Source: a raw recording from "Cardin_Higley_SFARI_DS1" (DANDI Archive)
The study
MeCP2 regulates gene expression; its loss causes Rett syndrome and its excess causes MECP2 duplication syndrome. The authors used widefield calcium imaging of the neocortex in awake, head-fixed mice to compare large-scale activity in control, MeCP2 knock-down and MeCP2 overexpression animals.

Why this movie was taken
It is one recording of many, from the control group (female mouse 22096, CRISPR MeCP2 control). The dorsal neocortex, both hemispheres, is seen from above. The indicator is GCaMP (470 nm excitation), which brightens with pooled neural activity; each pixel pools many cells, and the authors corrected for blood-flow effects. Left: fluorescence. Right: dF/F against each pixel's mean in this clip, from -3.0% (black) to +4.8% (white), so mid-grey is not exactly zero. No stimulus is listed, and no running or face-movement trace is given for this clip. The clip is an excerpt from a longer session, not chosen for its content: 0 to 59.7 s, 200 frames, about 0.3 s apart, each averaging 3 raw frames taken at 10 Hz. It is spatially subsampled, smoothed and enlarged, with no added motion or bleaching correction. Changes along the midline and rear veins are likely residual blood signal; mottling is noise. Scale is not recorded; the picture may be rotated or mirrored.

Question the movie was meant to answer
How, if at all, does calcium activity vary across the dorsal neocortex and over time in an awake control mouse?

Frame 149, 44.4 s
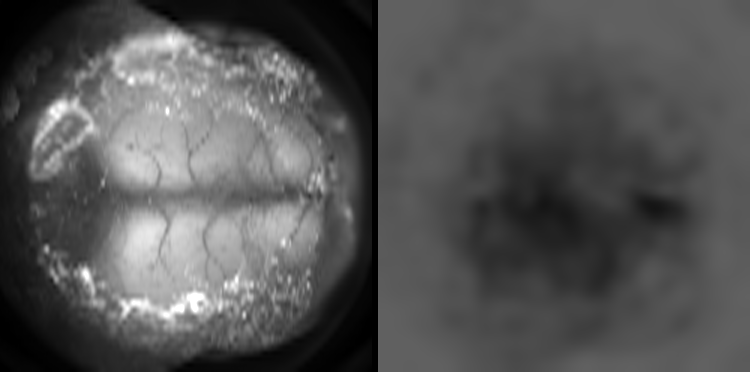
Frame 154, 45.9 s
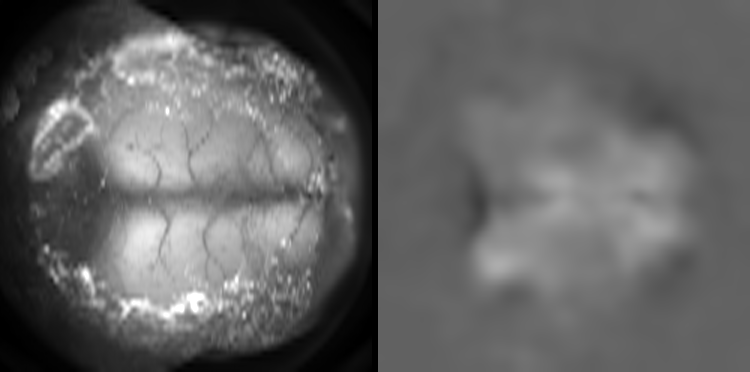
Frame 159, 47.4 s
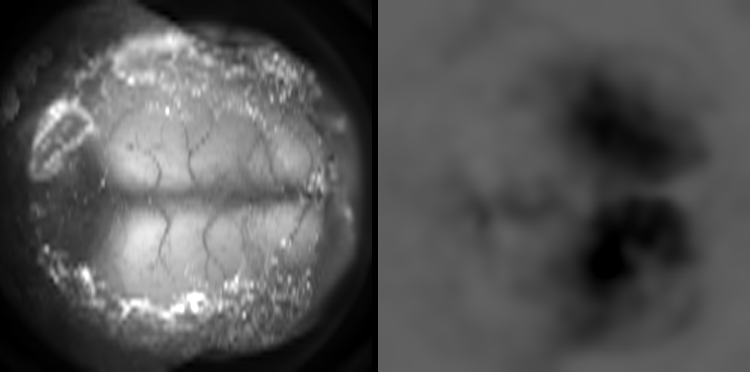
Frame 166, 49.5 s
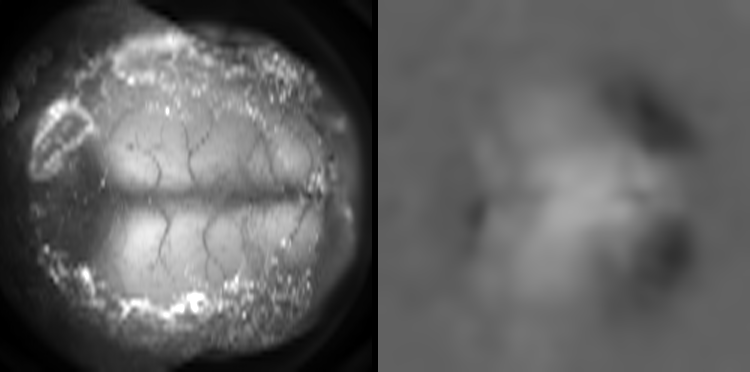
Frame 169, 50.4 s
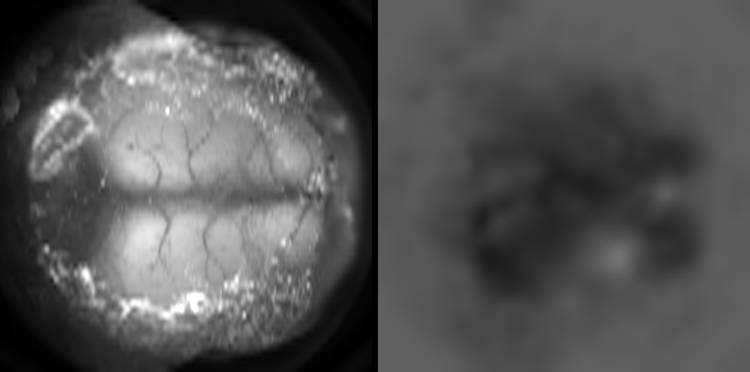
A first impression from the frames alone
Deepest silence of the clip is confined to the rear, mirror-symmetric, and out of proportion to the activation before it. Frames: paired patches between central and rear cortex dip at 47.1 s. By 47.4-47.7 s most of the rear on both sides is at the display floor (-3%) while frontal cortex is near its mean, and the quiet then moves forward. The rear had been only about 2-3% up at 46.2 s. The longer third burst (18.3-21.3 s) activated the rear as much or more, but no dip of this kind followed in rear lateral cortex, and the medial trough after it was shallower. Simple post-burst adaptation therefore fits poorly. A similar rear-off map returns at about 52.5-53.1 s. Inference: this may be a distinct suppression event, such as loss of visual or pulvinar drive, an eye closure, a local down state, or the suppression around hippocampal ripples that other work in awake mice reports for retrosplenial cortex.

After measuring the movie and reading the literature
Cortex quiets from rear to front, once deeply
Once in a minute of recording from one awake control mouse, the cortical signal dimmed first at the rear on both sides and then over most of the imaged cortex, more deeply than the burst before it predicts; smaller rear-first dips occur in another session of the same mouse, and the cause is untested.

What caused this dip cannot be tested here: the clip has no behaviour, reference channel or electrodes. What can be said is that one dip, at about 47-49 s, is real in the pixels. Rebuilt without clipping, parietal and visual cortex fell to about -3% and retrosplenial cortex to -3.6%, symmetrically.

The reader's main point survives in narrower form. The trough is deeper than after every other burst in the clip (14 parietal, 11 visual, 20 retrosplenial peaks, some sharing a trough), 4.6 to 5.6 residual SDs below a straight-line rule. That speaks against simple adaptation. Against exceptionality, the rear minimum is only borderline for phase-randomised surrogates (p = 0.053), and three other movies hold equally surprising falls.

'Confined to the rear' lasts under a second. By 48.6 s, 71% of the front mask was below -2%, compared with 68% of the rear. Half-fall runs from parietal (47.01 s) through visual, retrosplenial and central to frontal (47.44 s). Parietal is earliest on average at three thresholds, though the steps are mostly below one frame. The 52.5-53.1 s repeat is shallow in the rear and owes much of its contrast to a frontal burst.

Across the six movies, 8 rear troughs reach about -2 SD; only this one has the front lagging by more than 0.2 s. Yet the same mouse's other session shows two weaker rear-first dips that widen, so the sequence is not unique; its depth and clear lead are. I make no claim for other mice.

Around 4 of 4 wheel stops in two other mice the rear falls steeply, at 2 of 4 more steeply than anywhere else in the clip. This makes a state change my leading guess (about 40%). Front and rear fall together there, the windows are wide, and one mouse is a knock-down, so the comparison is weak.

Blood signal (about 25%) remains open: the timing suits it and bright edge tissue also reached its low. Weak vessel patterning and the lack of a dip after bigger bursts argue against it. Motion, clipping and illumination are effectively excluded. Averaging and excerpting could not create the dip, but the clip-mean baseline makes 'silence' relative, and a 2.3% excerpt cannot show rarity.

The nearest opened paper, PMC9876570, describes awake deactivation around ripples, fastest in retrosplenial cortex; the parietal lead here fits that poorly. The record reports no such event and no source paper was found. Next test: the full session with wheel, pupil and reference channel.

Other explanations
1. Residual blood-volume or correction error, about 25%. For: the dip follows activity by 1-1.5 s and lasts about 2 s; other movies show sinus-shaped residuals; bright tissue at the edge also reached its clip low, -0.7%, although it followed the bursts too, as scattered light would. Against: weak vessel patterning (r 0.11-0.13), larger bursts left no such dip, fall takes about 0.6 s. Decisive test, the reference channel, cannot be run here.

2. Local down state or travelling silent wave without behaviour, about 15%. For: ordered spread, symmetry. Against: one deep event, sub-frame delays, no electrodes.

3. Ordinary extreme of ongoing fluctuation, including non-linear adaptation, about 10%. For: p = 0.053; prediction residuals of -3.4 to -4.0 SD also occur in three other movies against -3.4 here. Against: straight-line residuals of -4 to -5.6 SD.

4. Hippocampal-ripple suppression, about 5%. For: PMC9876570 finds awake deactivation strongest and fastest in agranular retrosplenial cortex. Against: parietal leads retrosplenial by about 0.2 s here, and the dip lasts seconds.

5. Eye closure or loss of visual/pulvinar drive, about 5%. For: lasting low visual level. Against: parietal led and frontal cortex joined. No eye record.

6. Motion, clipping, illumination fault: effectively excluded.

Could projection, averaging or excerpting make it? They could not create a 3% symmetric dip. But dF/F is against the clip mean, so 'silence' means only below that mean, which bursts raise; averaging 3 frames limits timing; pooling and 5-pixel smoothing blur area borders; and 600 of 26,654 raw frames cannot show how rare it is.

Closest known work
Nearest: PMC9876570 (opened): awake mice, widefield voltage and glutamate imaging around ripples. Same: brief awake neocortical deactivation preceded by elevation, strongest at rear medial cortex. Differs: ripple-triggered voltage averages, retrosplenial fastest. Left as new: a single calcium event with a parietal lead and forward spread, not a new class.

PMC7096182 (opened): sleep and urethane; most regions deactivate about 250 ms before ripples, more in the medial and visual subnetworks. Differs: not awake, not calcium.

PMC5883328 (opened): voltage imaging; arousal depolarises then hyperpolarises V1 and auditory cortex, and only hyperpolarises LM and barrel cortex. Same: area-dependent suppression tied to state. Differs: behaviour measured; no forward-sweeping dip in the passages read.

PMC6510533 (opened): spontaneous fluctuations are largely bilateral, so the symmetry is expected. Differs: no such single event in the passages read.

PMC11116703 (opened): retrosplenial components depend on brain state; awake activity is fragmented. Differs: components, not a silent event.

PMC9722264 (not opened; abstract): slow-wave-like states with silent periods.

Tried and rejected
Motion: the first phase-correlation test gave exactly zero everywhere and was not trusted; a gradient method with a synthetic-shift control replaced it. Vessel-patterned dip: weak. My first count of repeats (none) was withdrawn after a systematic trough search and a look at rec_16170873 frames 27-31 and 115-118. Automated front lags beyond about 0.6 s in shallow troughs were ignored because the two regions may be on different events. Prediction from the past 3.6 s: frames 159-160 are this clip's largest negative surprises (-3.4, -3.3 SD), but three other movies have surprises of -3.4 to -4.0 SD. ROIs in the other mice were placed by eye; rear-off frames in rec_16170810 are shallow (at most about -0.9%) with larger medial, possibly venous, change.

